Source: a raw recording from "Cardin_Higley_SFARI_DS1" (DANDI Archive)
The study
MeCP2 regulates gene expression; its loss causes Rett syndrome and its excess MECP2 duplication syndrome. The collection compares large-scale neocortical activity in awake, head-fixed control, MeCP2 knock-down and MeCP2 overexpression mice.

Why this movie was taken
It is one recording of many, from female mouse 407 (CRISPR MeCP2 overexpression), and was not chosen for what it shows. Dorsal neocortex, both hemispheres from above; GCaMP brightens with pooled neural activity, and the authors corrected for blood flow. Left: fluorescence, fixed contrast, gamma 0.7. Right: dF/F against each pixel's clip mean, -2.2% (black) to +4.5% (white), smoothed, with dim and noisy pixels damped. Midline and rear-vein changes are likely residual blood signal; mottling is noise. No stimulus is listed. Wheel speed is 0 in every 2 s bin. Face movement (0-100 session scale) per 2 s from 0 s: 28 21 15 9 12 24 23 25 24 13 29 18 10 27 31 22 21 10 25 10 29 14 14 11 13 36 21 35 30 25. 200 frames, 0.3 s apart (3 raw frames averaged), 0 to 59.7 s, a short mid-session excerpt. Every 4th image line was used, then interpolated; motion and bleaching were not corrected. Spatial scale is not recorded; the view may be rotated or mirrored.

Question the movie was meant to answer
Does cortical fluorescence change during this minute, where and when, and does any change accompany face movement?

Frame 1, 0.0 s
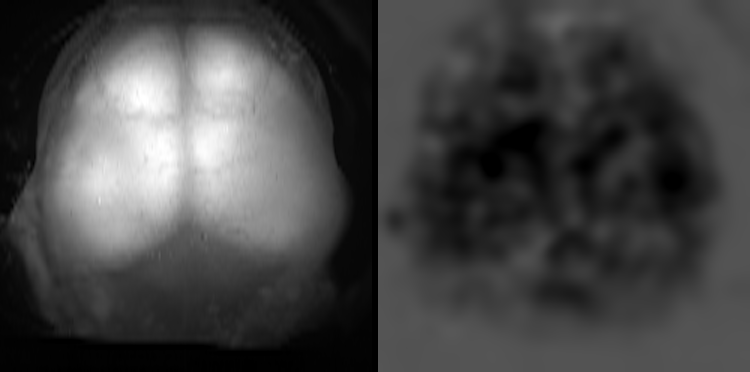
Both hemispheres of this awake, stationary mouse start the minute in a low-activity state, with GCaMP below its own clip average across most of the dorsal cortex. The deepest deficits are in paired patches flanking the midline about halfway back, probably medial sensorimotor cortex, and in a lateral patch in one hemisphere. The rough pairing would fit homotopic areas linked through the callosum, but the match is incomplete and the finer mottling is noise.

The sheet spans frontal motor areas, somatosensory cortex, and visual and retrosplenial cortex toward the rear. Each pixel pools calcium from many cell bodies and much neuropil, so it reports population activity smoothed by slow indicator decay, not single spikes. The uneven raw brightness probably reflects expression, illumination and vessels more than current firing.

In other awake mice, thalamic and corticocortical input, with cholinergic and noradrenergic arousal signals, raises broad cortical activity around facial movement even without running. Excess MeCP2 could alter that coupling by changing the expression of synaptic and excitability genes, but one animal without a control cannot show it. Face movement is fairly high in this first bin (28) while the cortex is low, so a simple instantaneous link is not evident; one frame cannot exclude a lag.

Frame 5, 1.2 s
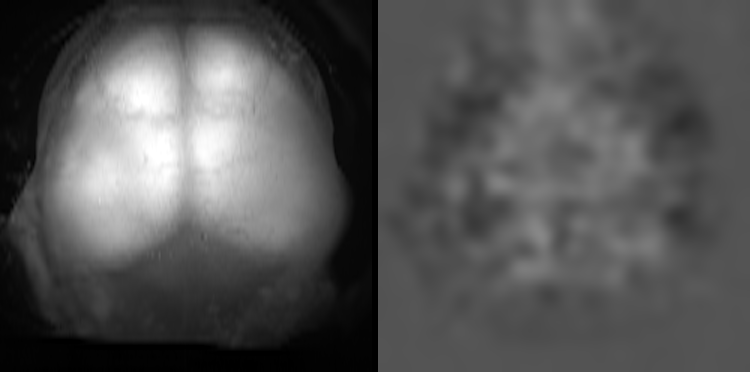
The cortex leaves its low-activity state abruptly and in both hemispheres together. GCaMP stays depressed through about 0.6 s, recovers to near its clip average by 0.9 s, and by 1.2 s sits slightly above it in medial cortex, from frontal to posterior areas. Lateral cortex on both sides lags and remains below average, so the recovery is strongest medially.

So broad and bilateral a rise probably reflects many neurons depolarizing together, through shared thalamic or corticocortical input, as in the slow synchronous fluctuations of other quietly awake mice. Most of it occurs within 0.3 s, fast for a blood-volume change, though a brief movement or illumination artifact is not excluded and part of the midline signal may be vascular.

The paired medial patches noted at 0.0 s shifted between frames, so they are weak evidence for homotopic coupling. The low and recovered states share one face-movement bin (28), so it cannot show whether movement accompanied the switch.

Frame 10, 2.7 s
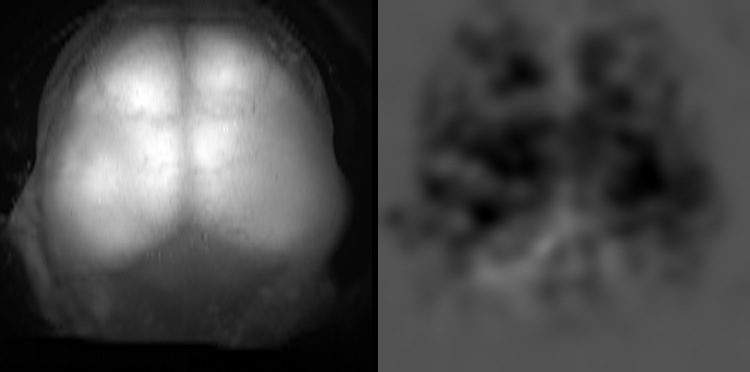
The cortex falls back into low activity in both hemispheres, so the recovery at 1.2 s was a brief rise rather than a lasting change of state. GCaMP is near its clip average by 1.5 s, mostly below it by 1.8 s, and by 2.4-2.7 s is deeply depressed across the middle of both hemispheres, probably somatosensory and adjoining motor cortex, with frontal patches joining by 2.7 s.

This descent is slower than the preceding rise. Indicator decay may shape its start, but the signal drops well below average and keeps deepening, so neurons are probably losing shared excitatory drive. A slow hemodynamic residue could contribute. The bilateral trough persists over successive frames, modestly strengthening the case for coordinated hemispheres, although common thalamic input would explain it as well as callosal coupling.

The relatively bright rear margin follows the midline and rear vein, so it is probably blood signal rather than spared visual or retrosplenial activity. Face movement eases only from 28 to 21, and the decline began in the earlier bin.

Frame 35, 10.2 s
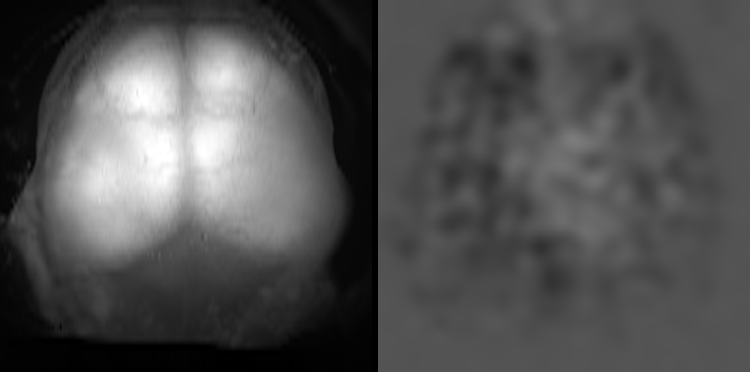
The cortex moves from broad, whole-sheet swings to regional events. GCaMP is near average at 3.9 s, sinks across both hemispheres from 4.5 to 6.0 s (to about -1.4%), and partly recovers by 6.3-6.6 s. At 6.9-7.2 s anterolateral and frontal cortex, probably frontal motor and adjoining face or forelimb areas, rises to about 0.5-0.8% in one hemisphere alone. From 7.8 s lateral patches brighten on both sides, and by 9.0 s anterolateral cortex reaches about 1.2-1.4% in both while central cortex stays near -0.8%. It weakens at 9.3 s and is gone by 9.9 s, leaving medial cortex near average at 10.2 s.

The mirrored event is stronger evidence for homotopic coordination than the earlier patches, and a global brightness artifact fits it poorly. Matched anterolateral populations probably fired together through callosal or shared thalamic input, but the earlier one-sided rise shows that similar areas can also be active singly.

Face movement falls from 21 through 15 to 9, and is only 12 around the bilateral event, before reaching 24 in the next bin. The rises could reflect motor preparation or a brief twitch hidden by 2 s averaging, but so few cannot show either.

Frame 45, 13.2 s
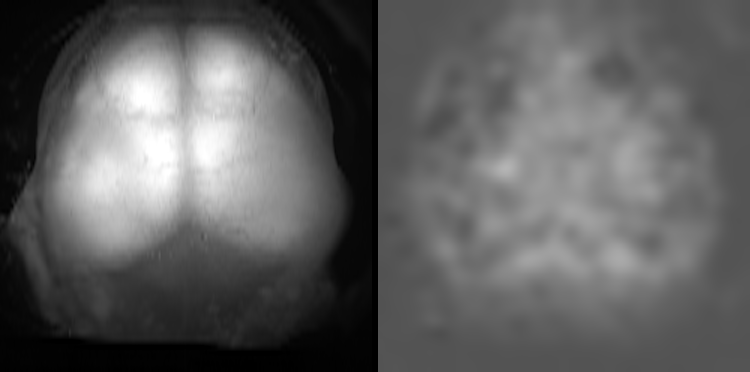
The cortex repeats the fall and fast rise of the opening seconds, from a shallower trough and with a higher rebound. GCaMP is slightly low at 10.5 s and above average at 10.8-11.1 s, falls first in lateral cortex on both sides by 11.7 s, and averages about 0.8% low across both hemispheres at 12.0-12.6 s. By 13.2 s most of the sheet is above average, strongest in paired patches partway out from the midline, at about 1.7%, probably somatosensory or adjoining parietal cortex.

A loss of shared excitatory drive over about a second, then near-synchronous re-excitation within 0.6 s, would fit this asymmetry. Frontolateral cortex rises least, by about 0.5% above average, so this rebound differs from the anterolateral event at 9.0 s and probably weights other populations. The bright rear margin may be venous, and a brief movement or brightness artifact could add to the uniform part.

Face movement has doubled from 12 to 24 and then holds at 23, but the trough and rebound share that last bin, so sustained face movement alone does not set cortical level.

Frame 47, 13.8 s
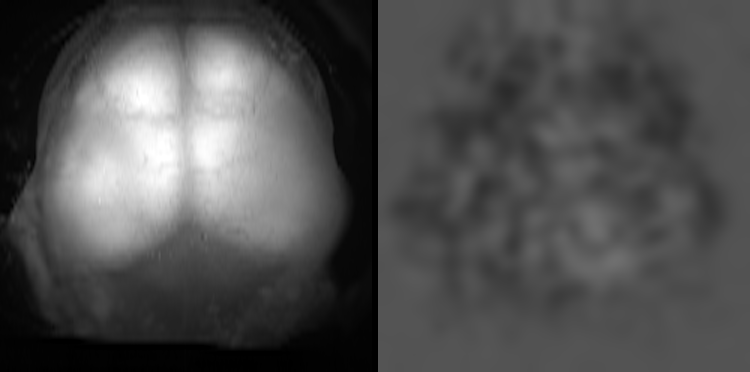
The cortex loses its rebound within about 0.6 s, so that rise, like the one at 1.2 s, was a brief bout of shared activity. GCaMP has halved across both hemispheres at 13.5 s, though still modestly above average in middle and posterior cortex. By 13.8 s frontolateral and far lateral areas on both sides, probably motor and lateral somatosensory cortex, sit about 0.5% below average, while posterior medial cortex stays near average.

Lateral and medial populations fall by similar amounts in each frame, so lateral cortex drops below average because it rebounded less, and shared excitatory drive has probably been withdrawn from both together. Part of the medial remainder may be residual blood signal. This fall is nearly as fast as the rise before it, which weakens my slow-fall, fast-rise description. So quick a drop implies that firing fell sharply and indicator decay did not hold the signal up; a brief movement or brightness artifact could also contribute to the widespread part.

Trough, rebound and collapse all share one face-movement bin (23), so their timing against movement remains unresolved.

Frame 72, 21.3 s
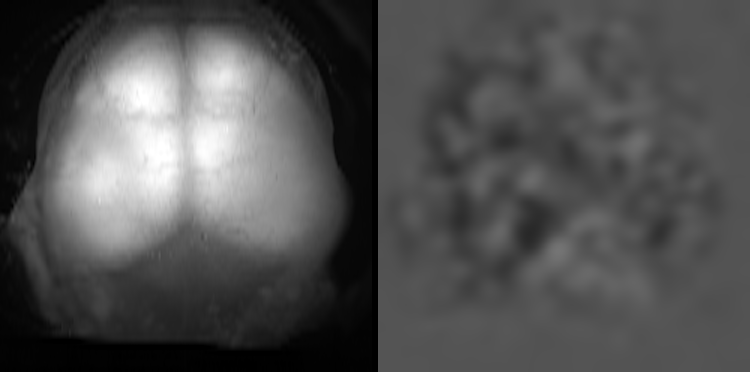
The cortex keeps alternating between low and moderately raised activity in both hemispheres, with a swing every two seconds or so and no lasting shift of state. GCaMP is about 1% low at 14.4-14.7 s, rises sheet-wide to about 0.6% at 15.6 s, and is low again at 16.2-17.1 s. Medial and posterior cortex rises at 17.4-17.7 s, the whole sheet sinks to its deepest point of this stretch at 18.6 s (about -1.2%), and central cortex on both sides leads a milder rise from 19.8 to 21.0 s that has gone by 21.3 s. Shared excitatory drive is probably waxing and waning.

The 14.7 s trough is somewhat deeper in paired patches flanking the midline, near where I saw them at 0.0 s, which modestly revives the case for matched medial populations quietening together. At 17.4 s anterolateral cortex stays about 0.5% low on both sides, so that rise is regional; its midline part may be vascular.

Face movement dips to 13 with the deepest trough and climbs to 29 with the 20.4-21.0 s rise, as arousal coupling would predict. The earlier low and rise pairs, however, share bins of 25 and 24, so movement at this resolution does not account for them.

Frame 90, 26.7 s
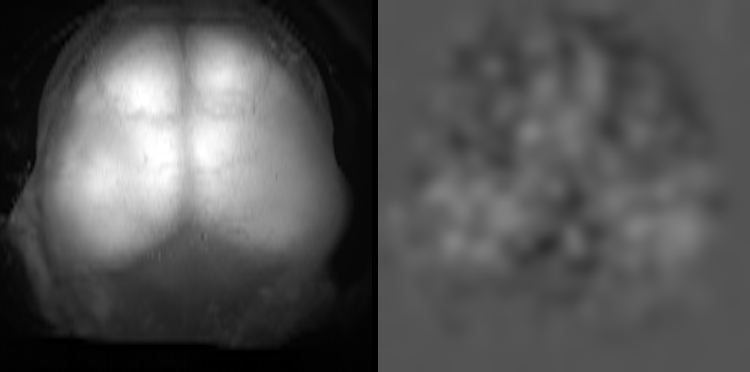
The cortex sinks into low activity in both hemispheres, then recovers first at its posterolateral edges. GCaMP is low at 21.6-22.2 s, rises slightly above average at 22.8 s, and is low again from 23.4 to 24.9 s, with the deepest patches along the posterior midline by the end, where residual blood signal may contribute. A posterolateral patch, probably visual or adjoining parietal cortex, stands out in one hemisphere from 24.6 s and in both at 25.2 s, while frontal and medial cortex is still low. The whole sheet dips once more at 26.1 s with the patch on one side spared. By 26.7 s both are clearly raised, at about 0.6-0.7%, a medial frontal strip has joined them, and frontolateral cortex and posterior midline patches lag.

This largely mirrored posterior onset contrasts with the anterolateral event at 9.0 s, so excitatory drive probably returns through different networks on different occasions. With no stimulus listed, the source is probably internal.

Face movement falls from 29 through 18 to 10 and returns to 27 around the recovery, as arousal coupling would predict. The posterolateral rise, however, appears within the low bin, so 2 s averages cannot say which led.

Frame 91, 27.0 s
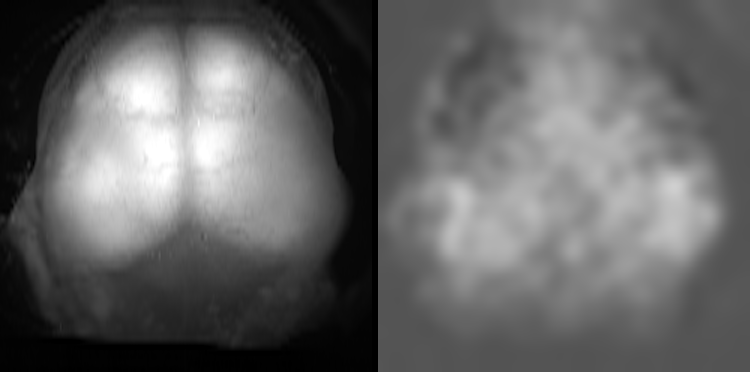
The posterior recovery grows into a near-sheet-wide rise within one 0.3 s frame, from about 0.2% to 1.7% on average. The posterolateral patches that led, probably visual or adjoining parietal cortex, brighten most, to above 2% and locally 3%. Medial cortex rises to about 2% from frontal to posterior areas, and the posterior midline patches that lagged at 26.7 s are now above average too. Frontolateral cortex stays near average in one hemisphere but climbs to about 1.3% in the other.

Excitatory drive that returned first to posterior networks has probably now recruited medial ones, through corticocortical spread or a growing shared thalamic or neuromodulatory input; these frames cannot separate them. A brief movement or brightness artifact could add to the uniform part, but the mirrored posterolateral peaks and the one-sided frontolateral lag argue against it being the whole cause.

This surge falls in the higher face-movement bin (27, after 10), consistent with arousal coupling, though the posterolateral onset still falls in the low bin.

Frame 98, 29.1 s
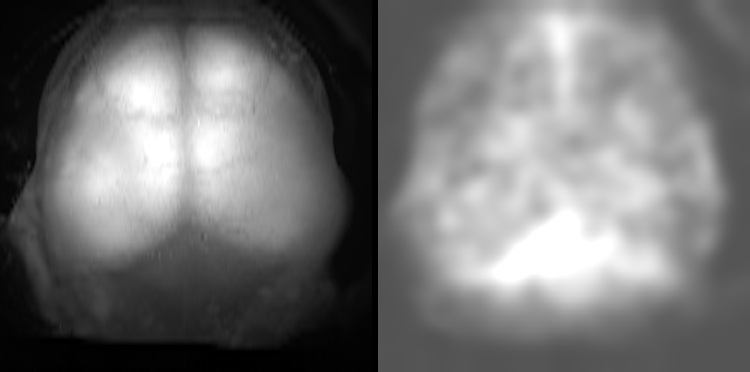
The cortex holds a raised state for two seconds and then rises further, across nearly the whole sheet. GCaMP in the probable visual and parietal patches eases only from about 2.5% at 27.3 s to 2% at 27.6 s, and the sheet never drops below about 1.3% on average, so the surge at 27.0 s began a sustained elevation. By 28.2 s both hemispheres are climbing again, and by 29.1 s most cortex sits roughly 2-3% above average, including the frontolateral areas that had lagged. Shared excitatory drive has probably persisted and widened, through thalamic or neuromodulatory input.

The strongest change probably isn't neuronal. From 28.2 s the rear margin brightens, first more on one side, then saturates across the midline as a frontal midline strip reaches almost 4%. This follows the veins, so it is probably residual blood signal, perhaps a vascular response, and blood or brightness changes may inflate the broad rise too.

Face movement reaches 31, the highest bin so far, fitting arousal coupling, but movement could also drive the vascular component.

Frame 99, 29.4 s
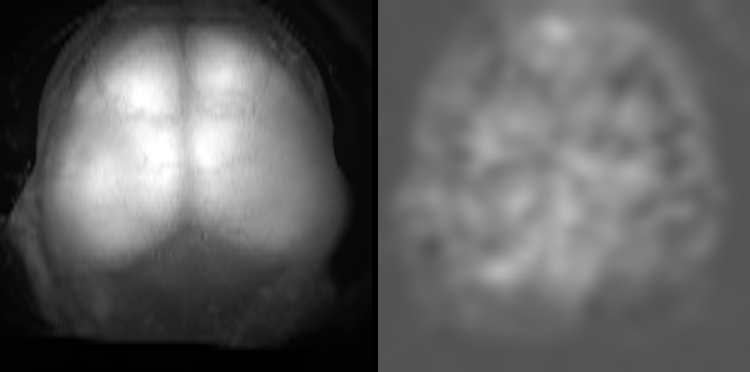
The cortex drops back from its sheet-wide rise in one 0.3 s frame, and much of that drop may not be neuronal. The rear margin falls from the 4.5% ceiling to about 2%, the frontal midline strip from almost 4% to about 1.6%, and cortex away from the veins from about 2.6% to 1.3%, so veins and cortex roughly halve together. Blood volume usually changes over a second or more, and a common step of this kind is also fast for many GCaMP versions, so a brief change in brightness or focus that scales the whole view could contribute. The vessels show no measurable sideways shift, which argues against the brain sliding across the field but not against movement in depth.

The modest, mottled elevation that remains, about 1.5-2% medially and 1% laterally in both hemispheres, could reflect continuing shared excitatory drive, with calcium and indicator decay.

Both frames share the highest face-movement bin so far (31), which would suit a movement-linked artifact as well as arousal, so this peak is weak evidence for coupling.

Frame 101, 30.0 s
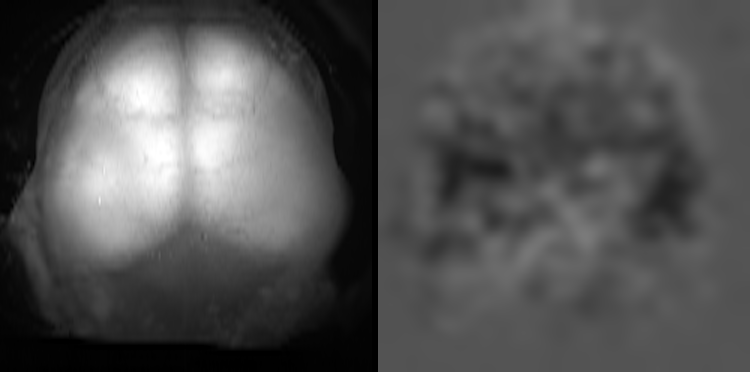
The cortex goes from modestly raised to low activity within 0.6 s, and lateral populations in both hemispheres end lowest. By 29.7 s GCaMP is about 0.9% above average in medial and posterior cortex but near average in lateral patches, mainly in one hemisphere. By 30.0 s a mid-lateral region on each side, probably somatosensory cortex, sits roughly 0.5-1% below average, locally more. Frontal and posterior medial cortex stays near average.

Lateral and medial cortex fall by almost equal amounts in each frame, so shared thalamic or corticocortical excitation has probably been withdrawn from both together, and lateral populations go negative because they started lower, much as at 13.8 s. The roughly mirrored troughs lie away from the rear vein, whose margin is now near average, so this stage looks more neuronal than the drop at 29.4 s, though a brightness change could contribute.

The first part of the descent falls in the high face-movement bin (31), and the larger last step falls at 30.0 s, the opening of the next bin (22), so the decline begins before the binned movement drops.

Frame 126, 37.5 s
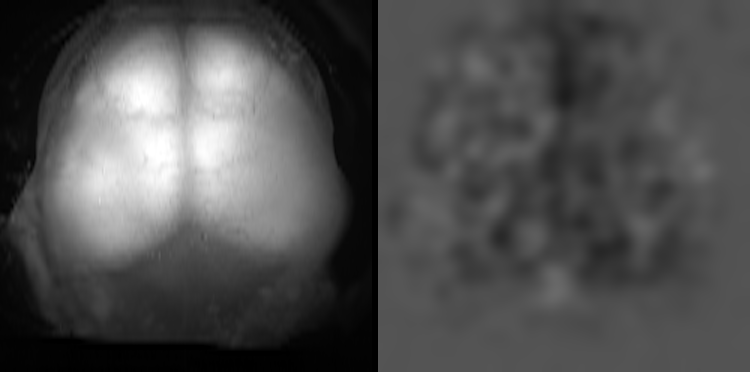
The cortex settles lower for these seven seconds, but brief rises interrupt it. The lateral trough persists on both sides at 30.3-31.2 s, and from 31.5 to 32.4 s low GCaMP, about -1%, covers frontal and medial cortex too, so shared excitatory drive has probably weakened across more networks.

At 33.3 s frontal and anterolateral cortex in both hemispheres, probably motor, rises to about 1%, with a weaker rise behind it, while the posterior margin stays low. Only small frontal patches remain at 33.6-33.9 s. This mirrored lift suggests callosal or shared thalamic input favouring frontal populations. Lateral cortex on both sides rises briefly at 34.8 s, and at 36.6-36.9 s most of both hemispheres jumps to about 0.6%, locally over 1%, before falling slightly below average by 37.5 s. A narrow dark band along one anterolateral edge at 36.6 s leaves a local tissue or optical artifact possible.

The frontal midline strip, low from 33.6 s onward, follows the vein, and the dark posterior bands lie near the rear vein; both may be blood signal.

Face movement runs 22, 21, 10, then 25. The lows around 35 s and the broad 36.6 s rise fit arousal coupling, but the 32.4 s trough and frontal lift share one bin (21).

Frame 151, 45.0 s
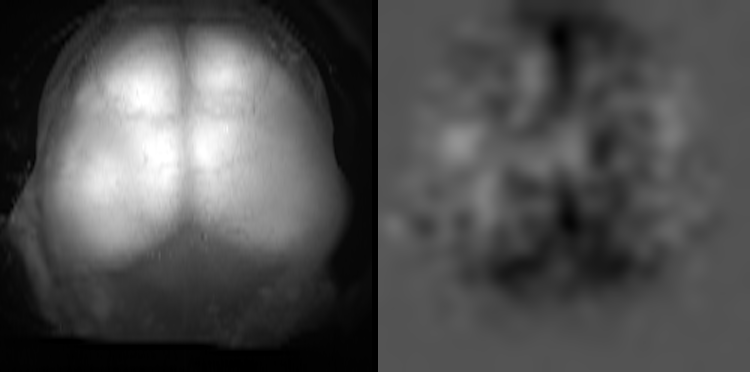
The cortex produces a strong bilateral anterolateral event and then a brief sheet-wide rise, within an otherwise subdued stretch. At 39.6-39.9 s an arc of frontal and lateral cortex in one hemisphere, probably sensorimotor, climbs to about 1.5-2% with almost no counterpart opposite. The other hemisphere joins at 40.2 s, and at 40.5 s both arcs average about 2%, locally 2-3%, while posterior medial cortex stays below average. Activity probably started in one sensorimotor network and recruited its partner 0.3-0.6 s later, through the callosum or a growing shared thalamic input.

The arcs fade by 41.1 s, most of both hemispheres reaches about 0.8% at 41.4 s, strongest centrally, and GCaMP is back below average by 42.0 s. Widespread excitatory drive may have returned briefly, but narrow dark bands along both anterolateral margins suggest a local tissue or optical artifact. At 44.7-45.0 s a lateral patch on one side rises, more weakly on the other, while the frontal midline and rear margin darken, probably from residual blood signal.

Face movement is 10 during the one-sided onset, 29 during the bilateral peak and sheet-wide rise, and 14 afterward. The bilateral events fit arousal or motor coupling, yet the onset falls within the low bin.

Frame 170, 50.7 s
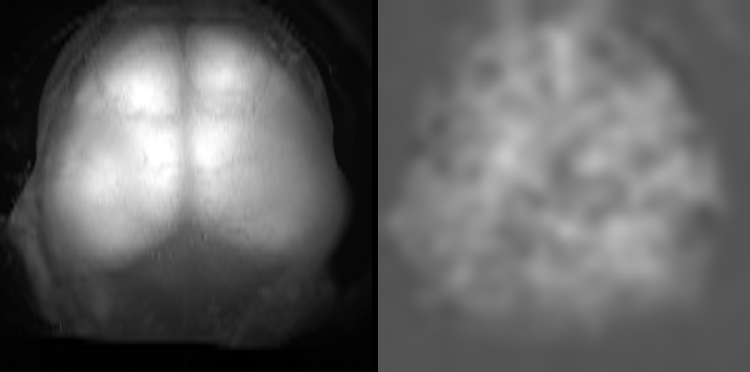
The cortex climbs out of a mostly medial and posterior low over about four seconds, more gradually than its earlier jumps, and ends in a sheet-wide rise. Frontal and central cortex rises briefly on both sides at 45.3 s. At 45.9-46.8 s medial and posterior GCaMP is about 0.7-0.9% low while lateral cortex is nearer average. Posterolateral and lateral patches recover first, on one side at 46.5 s and on both by 47.1-47.4 s. Frontal cortex then steps up to about 1% at 48.6 s, and by 49.2-49.5 s frontal and anterolateral areas on both sides, probably motor and somatosensory, reach about 1-1.8% while posterior medial cortex stays low. By 50.7 s most of the sheet, including posterior cortex, is roughly 1.5-2.5% above average.

Excitatory drive probably returned to lateral and then frontal networks before posterior medial ones. The final step is less certain: the frontal midline strip flips from below average to about 2.3% in the same 0.3 s, so blood signal or a brightness change may inflate it.

Face movement stays at 11-13 during the early recovery, then reaches 36, the clip's maximum, in the bin containing 50.7 s. The final rise fits arousal coupling, but recovery began before the high-movement bin, perhaps reflecting building arousal.

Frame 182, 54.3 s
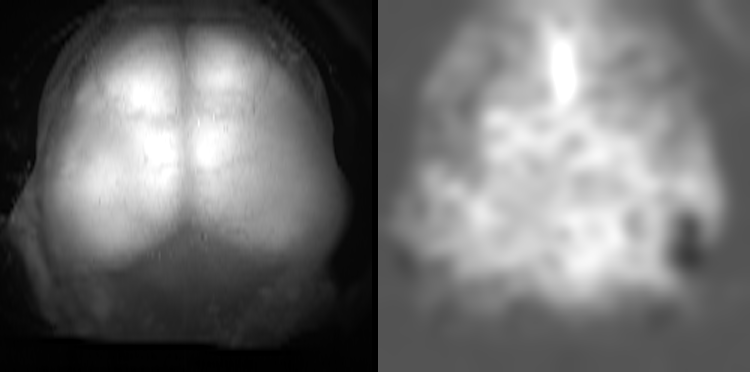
The cortex goes through a series of brief surges on a raised baseline, the last the strongest yet. GCaMP climbs from about 1.4% at 51.0 s to 2.2% at 51.6 s, highest in posterior and central cortex of both hemispheres, then falls to about 0.5% by 52.2 s. It jumps again at 53.4 s to about 2.3%, with medial cortex near 3%, eases to 1.4% at 53.7-54.0 s, and reaches 2.7% at 54.3 s, with central and medial cortex at 3-4% and frontolateral areas lagging.

Repeated pulses of shared thalamic or neuromodulatory excitation would fit, favouring medial and posterior networks. The frontal midline strip rises with every surge, however, to about 2.4%, 3.5% and then saturation, so blood signal or a whole-view brightness change probably inflates each peak. A one-sided dark posterolateral spot at 54.0-54.3 s also suggests a local tissue or optical artifact, though the vessels show no measurable sideways shift.

Face movement runs 36, 21, then 35. The first and last surges fit arousal coupling, but the 53.4 s surge falls in the lower bin (21), so high binned movement is not needed for one.

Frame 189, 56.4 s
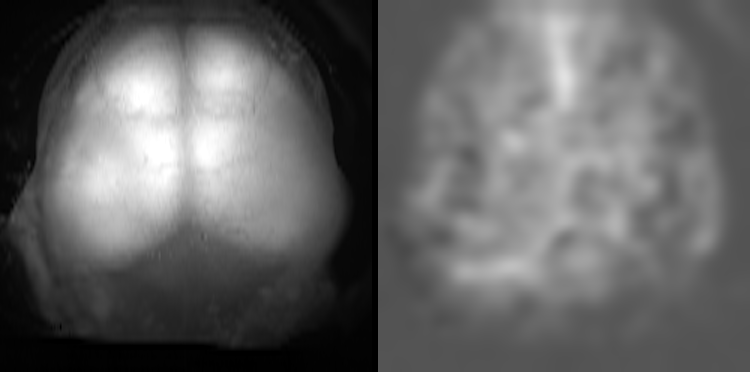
The cortex has another, larger surge inside its raised state, then subsides. GCaMP falls from about 2.7% to 1.8-1.9% on average by 54.6-54.9 s. At 55.2 s it jumps across both hemispheres to at least 3.1%, strongest in medial and posterior cortex and exceeding the 54.3 s peak. It holds near 2.4-2.7% through 56.1 s and eases to about 1.5% by 56.4 s, with lateral cortex lowest.

Sustained thalamic or neuromodulatory drive probably holds many populations active, while the slower decline after 55.2 s fits waning activity plus calcium and indicator decay. The peak itself is less trustworthy: the posterior midline and rear margin saturate at 55.2 s, and the dark posterolateral spot fades before a fainter one appears in the opposite hemisphere, suggesting blood signal or local tissue movement in depth, since the vessels show no measurable sideways shift.

Face movement stays high (35, then 30), fitting arousal coupling, but the dip, second surge and early decline share one bin.

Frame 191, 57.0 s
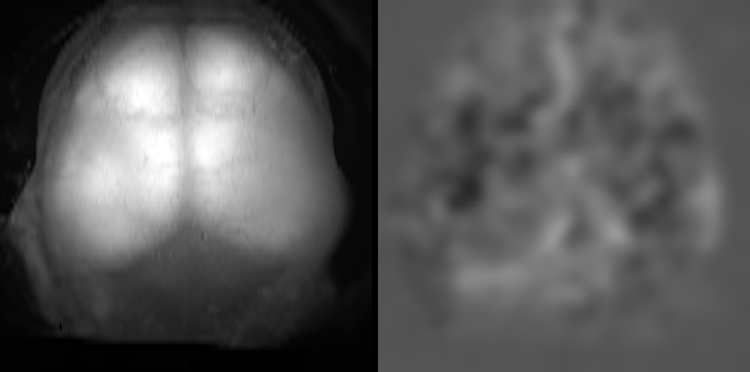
The raised state gives way to a patchy, shallow low, and lateral populations in both hemispheres reach it first. By 56.7 s GCaMP drops just below its clip average in a mid-lateral patch on each side, probably somatosensory cortex, while medial and posterior cortex stays about 1% raised. By 57.0 s the darkest patches, clearer in one hemisphere, approach 1% below average and have spread toward central cortex, leaving frontal and posterior areas somewhat above average.

Medial cortex falls at least as fast as lateral cortex, so shared thalamic or callosal excitation has probably faded from both together, and lateral networks cross their average first because they were less raised, as at 29.7-30.0 s. The remaining frontal midline strip and the paired streaks diverging from the posterior midline follow the veins, so they are probably residual blood signal rather than spared activity.

The whole fall lies within one fairly high face-movement bin (30), so sustained movement evidently does not hold the cortex up, though timing within the bin is unresolved.

